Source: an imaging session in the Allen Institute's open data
# Four somatostatin cells in visual cortex: the picture drives them, arousal scales them, and the drifting eye changes what they prefer

A mouse that has learned to report a change of picture may also learn to guess. This one sat almost still for an hour and tried a quick lick about every four seconds. Nearly every try came with a brief widening of the pupil, and the tries left a mark in its primary visual cortex. Four inhibitory cells there answered the next flash of an unchanged picture about 40% more strongly, on average. On a blank screen, licking did next to nothing to them.

Meanwhile the mouse's eye slid slowly sideways and jumped back, roughly once a minute. That movement was enough to reverse which of two pictures a cell preferred. Knowing the picture predicted only 18% of the variation in these cells' responses. Knowing also the animal's arousal and eye position predicted 43%. Nearly a third of what looks like erratic activity followed what the mouse was doing.

## The cells and the experiment

Somatostatin (Sst) cells are one of the main classes of cortical inhibitory neuron. Other work shows that in the upper layers of visual cortex they are excited largely by surrounding pyramidal cells, and that they help suppress responses to large stimuli (Adesnik et al., 2012, reviewed by Barker and Baier, 2013). Many send their axons to pyramidal dendrites. They also inhibit, and are inhibited by, interneurons that make vasoactive intestinal peptide (VIP). An Sst cell's activity thus reflects both how hard the nearby cortex is working and how much feedback inhibition the circuit is allowing.

The four cells, called A to D here, lay 275 µm deep, probably in lower layer 2/3, and 90 to 330 µm apart. They carried the calcium indicator GCaMP6f and were imaged 31 times a second in a five-month-old male mouse, head-fixed on a running wheel. A "response" below is the percentage rise in a cell's fluorescence 150 to 400 ms after a flash begins. Four-cell averages weight each cell equally.

Eight photographs, familiar from 32 earlier sessions, were flashed for a quarter of a second every three quarters of a second. One picture repeated until it was replaced by another, and a prompt lick then earned water. Licking early postponed the change. Occasionally a flash was left out. Five minutes of grey screen preceded and followed the task, and ten repeats of a 30-second film ended the session.

The mouse caught 101 of 141 changes, flagging near the end, and licked at 5 of 20 sham changes. Only 101 of its 743 bouts of licking earned water. It moved faster than 5 cm/s for just 0.2% of the task, so arousal can be seen here almost free of running.

## 1. The cells need something to look at

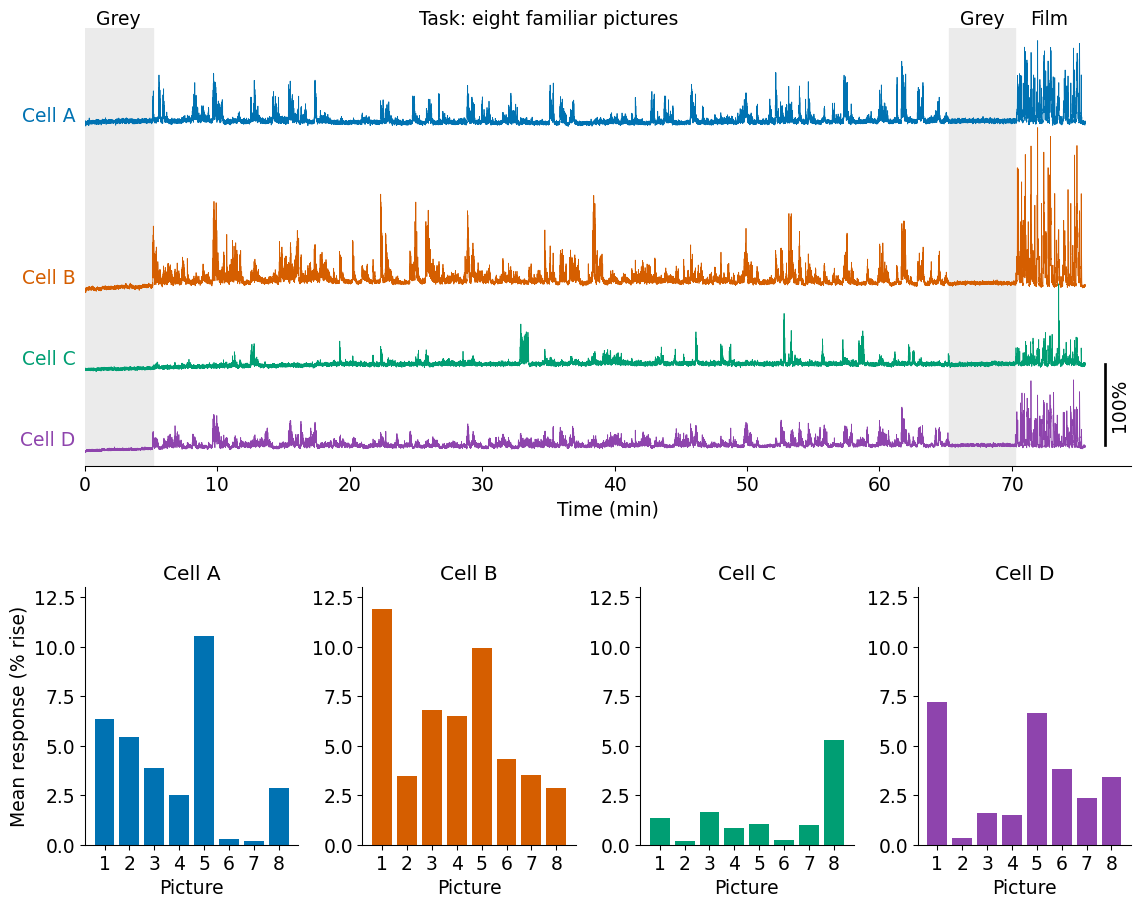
The traces show the whole session, and the bars show each cell's mean response to each picture. The four cells produced 2,020 detected calcium events during the task, 1,164 during five minutes of film, and none in ten minutes of grey screen (a long burst counts as several events). The mouse was not simply drowsy then. In the second grey period its pupil covered much the same range as in the task. Sparse or steady firing could have escaped detection, but the bursts that pictures evoke were absent.

Flashed pictures gave 3 to 14 events per minute in each cell. The film gave 21 to 100, about seven times more in every cell, and the response pattern recurred across repeats (correlations of 0.40 to 0.62, against chance limits near 0.1). Rates were already this high in the first three repeats, when the mouse barely moved. Later it ran at 12 to 18 cm/s through one ineffective stretch of film, and cells A, B and D stayed at baseline.

These cells probably need many pyramidal neighbours to be active together, which a moving scene may achieve better than a brief still. But pictures were on screen only a third of the time, so per second of viewing the film's advantage was nearer twofold, and the pupil was also wider.

## 2. They are selective, and their large responses come in runs

The cells did not all report the same average of cortical activity. Cell B responded to nearly everything, with a fourfold range from weakest picture to strongest. Cell A rose by 11% for its best picture and by 0.3% or less for two others. Cell C responded three times more to picture 8 than to any other. Preferences held from the first half-hour to the second (correlations of 0.82 to 0.99).

Responses began about 50 to 140 ms after the flash and peaked at 220 to 370 ms. The picture affected the timing: cell B reached half its peak at about 90 ms for picture 2 and 210 ms for picture 7, although the two responses were equally large. Inhibition from one cell can therefore arrive early or late in a flash, presumably depending on how quickly that picture recruits its inputs.

Most single flashes did little. A response stood clear of the noise on 20% of flashes in A, 43% in B, 9% in C and 35% in D. No cell responded on 39% of flashes, and all four on only 1.4%. The largest tenth of responses supplied 39 to 52% of each cell's total. An unusually large response tended to be followed by another, with correlations of 0.52 to 0.66 at the next flash and 0.31 to 0.37 six seconds later. If the picture had changed in between, the six-second correlation was at most 0.13. Something slow, and specific to the picture, was setting the size of the response.

## 3. Responses rise for about a second and a half after a guess

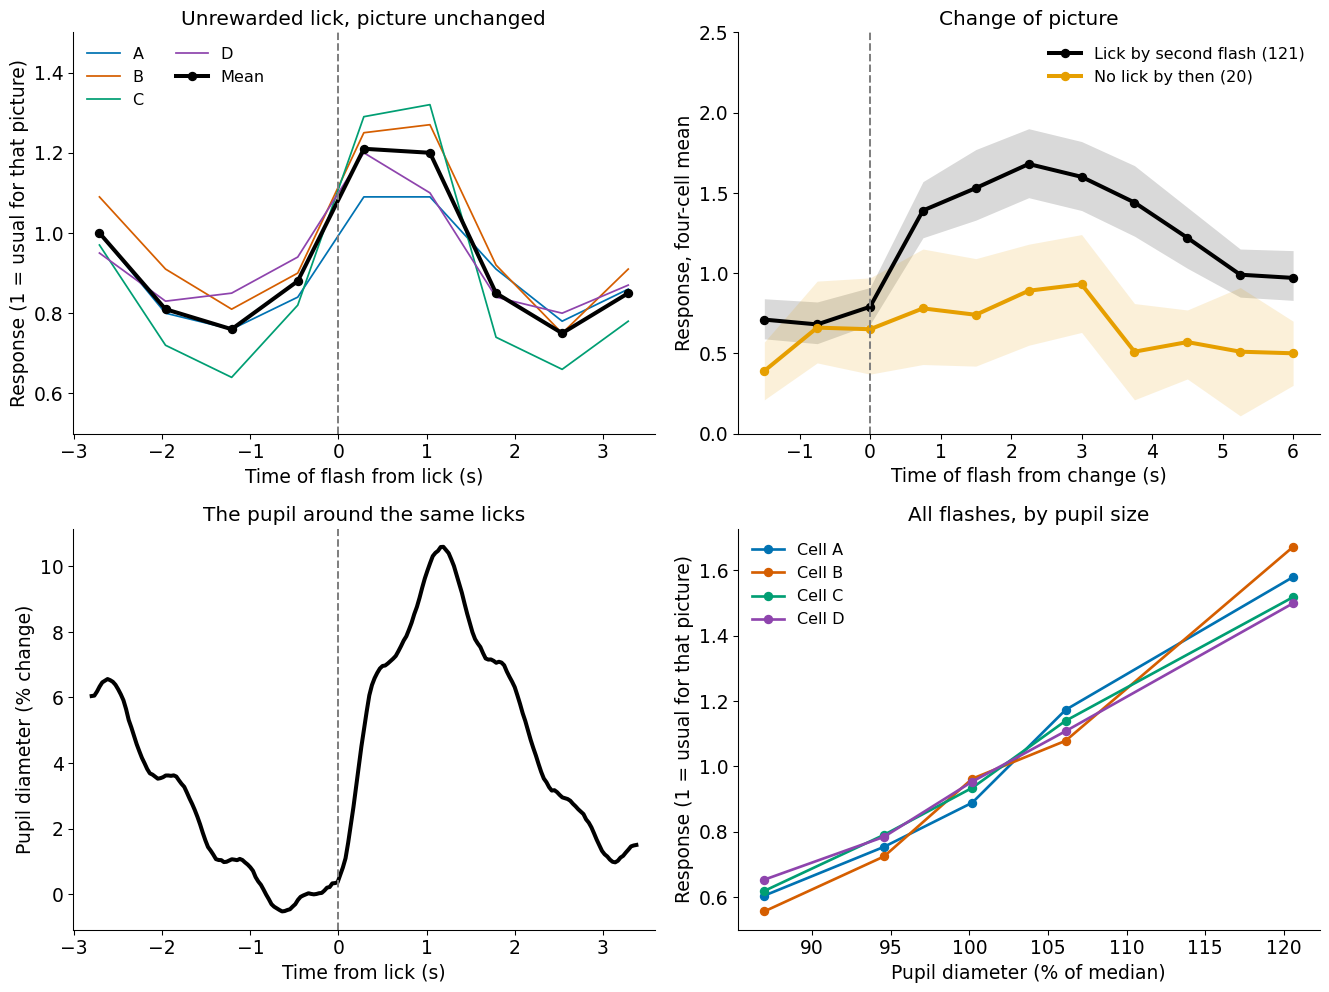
The left panels follow unrewarded licks made while the picture stayed the same. Across 456 such bouts, typically of two licks, the flash after the lick evoked 39% more than the flash before it (95% interval, 27 to 53%). All four cells did this, by 27 to 59%, and their combined response rose in about two bouts out of three. With the lick times shifted to unrelated moments, the increase never exceeded 17%.

The response sank to 0.76 of its usual size about a second before the lick, rose to 1.2 for the two flashes after it, and was low again by the third. The pupil widened by about 10%, peaking 1.2 seconds after the lick. Because a guess was typically followed by another 4.3 seconds later, these cells waxed and waned through the task at a pace set by the mouse.

Licking alone did not activate them. Thirty bouts on the grey screen also widened the pupil, yet changed fluorescence by 0.3% or less. When a lick happened to be followed by an omitted flash, no response appeared. The brain does shift slightly during a lick, but an artefact of that movement should have shown up in both cases. The increase persisted when the wheel was still, and the glow of surrounding tissue changed far too little to explain it. Shifts of eye position predicted an increase of only about 7%, and the half of bouts with the steadiest eye still gave 25%.

The link to arousal was graded. From the smallest third of pupil dilations to the largest, the increase went from 26% to 42% to 62%. Over the whole task (lower right), responses were 2.6 times larger in the widest fifth of pupil sizes than in the narrowest, and still 2.1 times larger at matched eye positions. The scaling looked uneven. With a wide pupil, cell A's response to picture 5 more than quadrupled, about half of this traceable to eye position, while its response to picture 8 did not grow.

In other experiments, rapid dilations track noradrenaline-releasing axons in cortex, and longer ones track acetylcholine-releasing axons (Reimer et al., 2016). Running boosts Sst cells during visual stimulation but hardly affects them in darkness (Pakan et al., 2016). In that study even a grey screen allowed the boost, whereas the much smaller act of licking needed a picture here. A likely mechanism is that arousal strengthens the visual drive reaching these cells, or brings them nearer to threshold. The increase does not fit the simplest scheme in which arousal activates VIP cells and so shuts Sst cells down. A wider pupil also admits more light, and that contribution cannot be separated here.

## 4. The rise after a change comes too late to signal it

The event that mattered most to the mouse drew no special response at first (upper right of the same figure). The first flash of a new picture evoked 0.76 of that picture's usual response. The second evoked 1.7 times as much as the first, and the fourth about twice as much. The response then subsided over some three seconds.

This looks like inhibition that is withheld from a new stimulus and builds with repetition. The animal's behaviour explains part of it. Changes only occur after the mouse has refrained from licking, which is when these cells are least responsive. Ordinary repeats after a similar pause evoked 0.75 of the usual response, practically the same as a change. Most changes were then followed by licking and a widening pupil. The step from first flash to second was 1.8-fold on the 121 changes with a lick by then, and 1.2-fold on the 20 without. Those 20 are too few to show a firm difference, and most came in the last quarter-hour, as the mouse was flagging.

Licking is not the whole story. A mere guess gave a step of about 1.4-fold, whether it had one lick or several. Yet the step was 2.3-fold on 19 misses in which the mouse licked too late, briefly and for no water. Arousal and eye position predicted about half of the rise from first flash to fourth. The rest may reflect repetition, or arousal that the pupil does not capture. Sst cells in layer 4 are known to become more active as a stimulus grows familiar (Hayden et al., 2021), and a related process could contribute.

The first response did not reliably distinguish hits from misses, and the mouse typically licked at 0.48 seconds, before the second flash arrived. The extra Sst activity therefore followed the decision.

## 5. A slow drift of the eye changes which picture a cell prefers

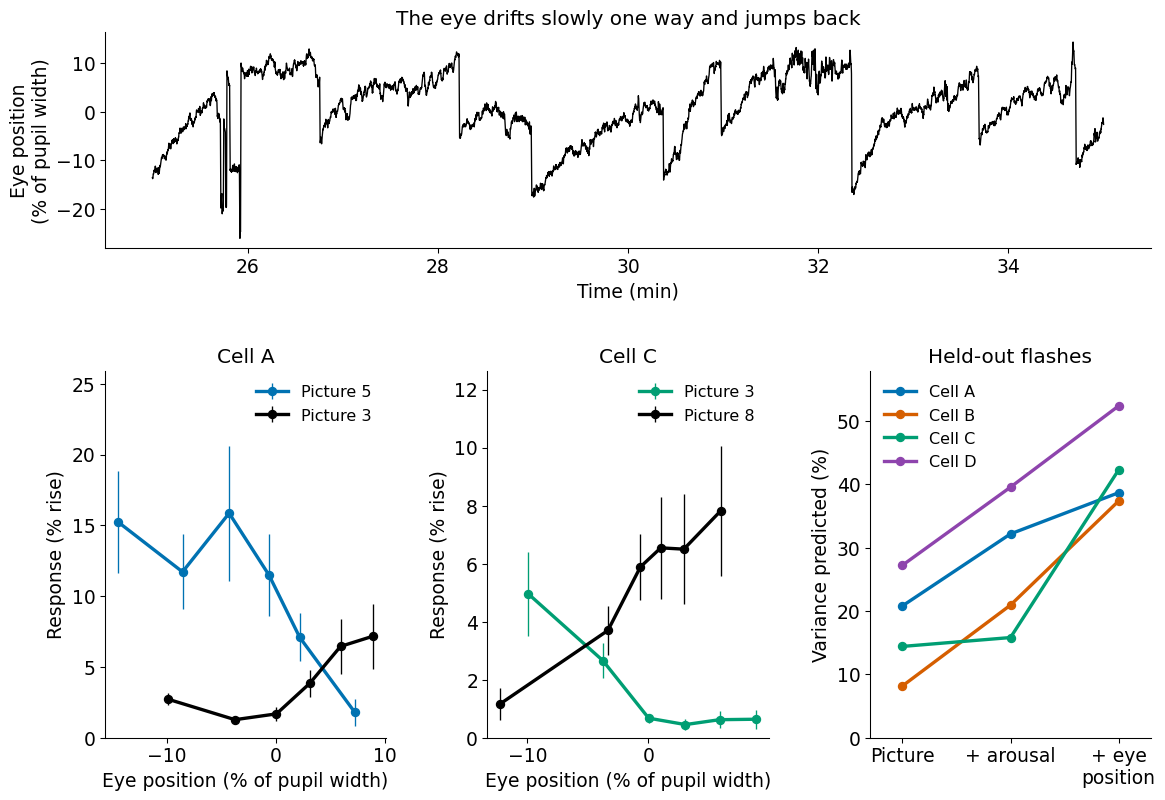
The eye traced a sawtooth, shown here for ten minutes. It made 68 sideways jumps during the task, a median of 47 seconds apart, and 87% went in the same direction. Between jumps it crept back. Its usual range of positions spanned about a quarter of the pupil's width, very roughly 10 degrees judging from the size of the eye.

The lower panels show two of the clearest consequences. With the eye in one outer third of its range, cell A responded by 14% to picture 5 and 2% to picture 3. In the opposite third that preference was gone, at 3.5% and 6%. Cell C reversed outright, favouring picture 3 over picture 8 on one side (4% against 2%), and picture 8 on the other (7% against 0.6%). Cell B responded to picture 7 by 9% on one side and not at all on the other. The bars in the first figure are thus averages over quite different preferences.

The effect was general. In stretches of the task held out for testing, picture identity predicted 8 to 27% of each cell's response variance. Adding arousal, meaning pupil, licks and wheel movement, raised this to 16 to 40%. Adding eye position raised it to 37 to 52%. Eye records shifted in time gave no such benefit, and neither elapsed time nor brain motion explained much. Across 62 jumps during an unchanging picture, the shift in response followed what the new eye position predicted (rank correlation 0.60).

Cells A, B and D responded about twice as strongly overall on the side to which the eye jumped. But most of the benefit of knowing eye position came from its different effect on each picture. That argues against a cell slipping out of focus, or a general signal about gaze, as the main cause, since either should scale all pictures alike. The probable mechanism is that the eye moves different parts of the photograph onto the patch of retina that feeds the cell. A shift this large could matter even to a cell that pools widely. It also explains a little of the slow, picture-specific runs of large responses. A recent preprint attributes much of the variability in marmoset visual cortex to small eye movements (Ressmeyer et al., 2026). Receptive fields were not mapped here, so the explanation remains an inference.

## 6. A missing flash evokes nothing and weakens the next response

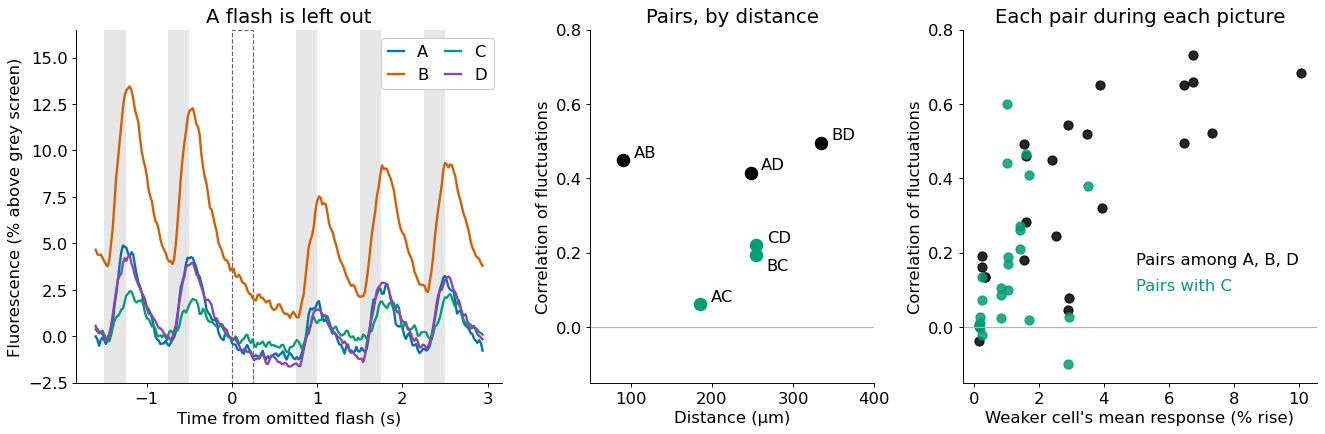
When an expected flash was omitted (dashed outline, left), fluorescence simply continued to fall. No cell showed a clear response on more than one of 155 omissions. When the picture returned, it evoked 0.74 of the response before the gap, compared with 0.92 in matched uninterrupted sequences. The drop was clear in A, B and D, strongest in A at 0.57, and uncertain in C. Allowing for arousal and eye position left a smaller deficit, of 13%.

A cell recovering from fatigue should respond more after a rest, and these responded less. In this same task, VIP cells ramp up during omissions of familiar pictures and continue until the next flash (Garrett et al., 2020). Their inhibition would be strongest just as the picture returns, which makes them a good candidate. Alternatively, the excitatory synapses onto Sst cells, which typically strengthen with repeated use, may lose some of that strength during the gap. The indicator could also exaggerate the drop, because it responds more steeply when calcium is already raised.

## 7. Cells fluctuate together when the same picture drives them

The other two panels compare pairs of cells. Cells A, B and D had similar picture preferences (correlations of 0.53 to 0.75), and their flash-to-flash departures from the average response were correlated at 0.42 to 0.50. Cell C had different preferences and shared less with them, at 0.06 to 0.22. Three or more cells responded together on 13% of flashes, against 7% expected from their preferences alone.

Proximity did not explain this in the task. The most strongly correlated pair, B and D, was the farthest apart, at 330 µm. What mattered was whether the picture drove both cells (right). Correlations averaged 0.56 when both responded by more than 3%, and 0.06 when either responded by less than 1%. Cells A and B were correlated at 0.69 during picture 5, which drove both, and not at all during picture 7, which left A silent. Even the outsider C was correlated with B at 0.60 during picture 7. On the grey screen, no pair exceeded 0.06.

Arousal and eye position explained only part of the coupling, leaving correlations of 0.26 to 0.39 within the trio. The three may draw on overlapping groups of pyramidal cells, but they need not form a private circuit. A single fluctuating gain acting on all four would give much the same pattern, because it shows only in cells that are responding. Six pairs cannot establish a rule, and during the film the nearest pair was the most correlated.

## What this suggests about the circuit

In this mouse, Sst activity depended on three things together: whether there was a picture, where it fell on the retina, and how aroused the animal had just become. The cells gave no sign of announcing surprise, whether a changed picture or a missing one.

One guess about function follows. The mouse's waiting leaves these cells at their least responsive just when a change can occur, and its action brings them back. If their output tracks their calcium, pyramidal dendrites would be relatively free of this inhibition while evidence is awaited, and more restrained once the animal has committed itself. Testing that would require recording the pyramidal cells and manipulating the Sst cells. These four were also only the ones active enough to be picked out in a single plane, and quieter neighbours may behave differently.

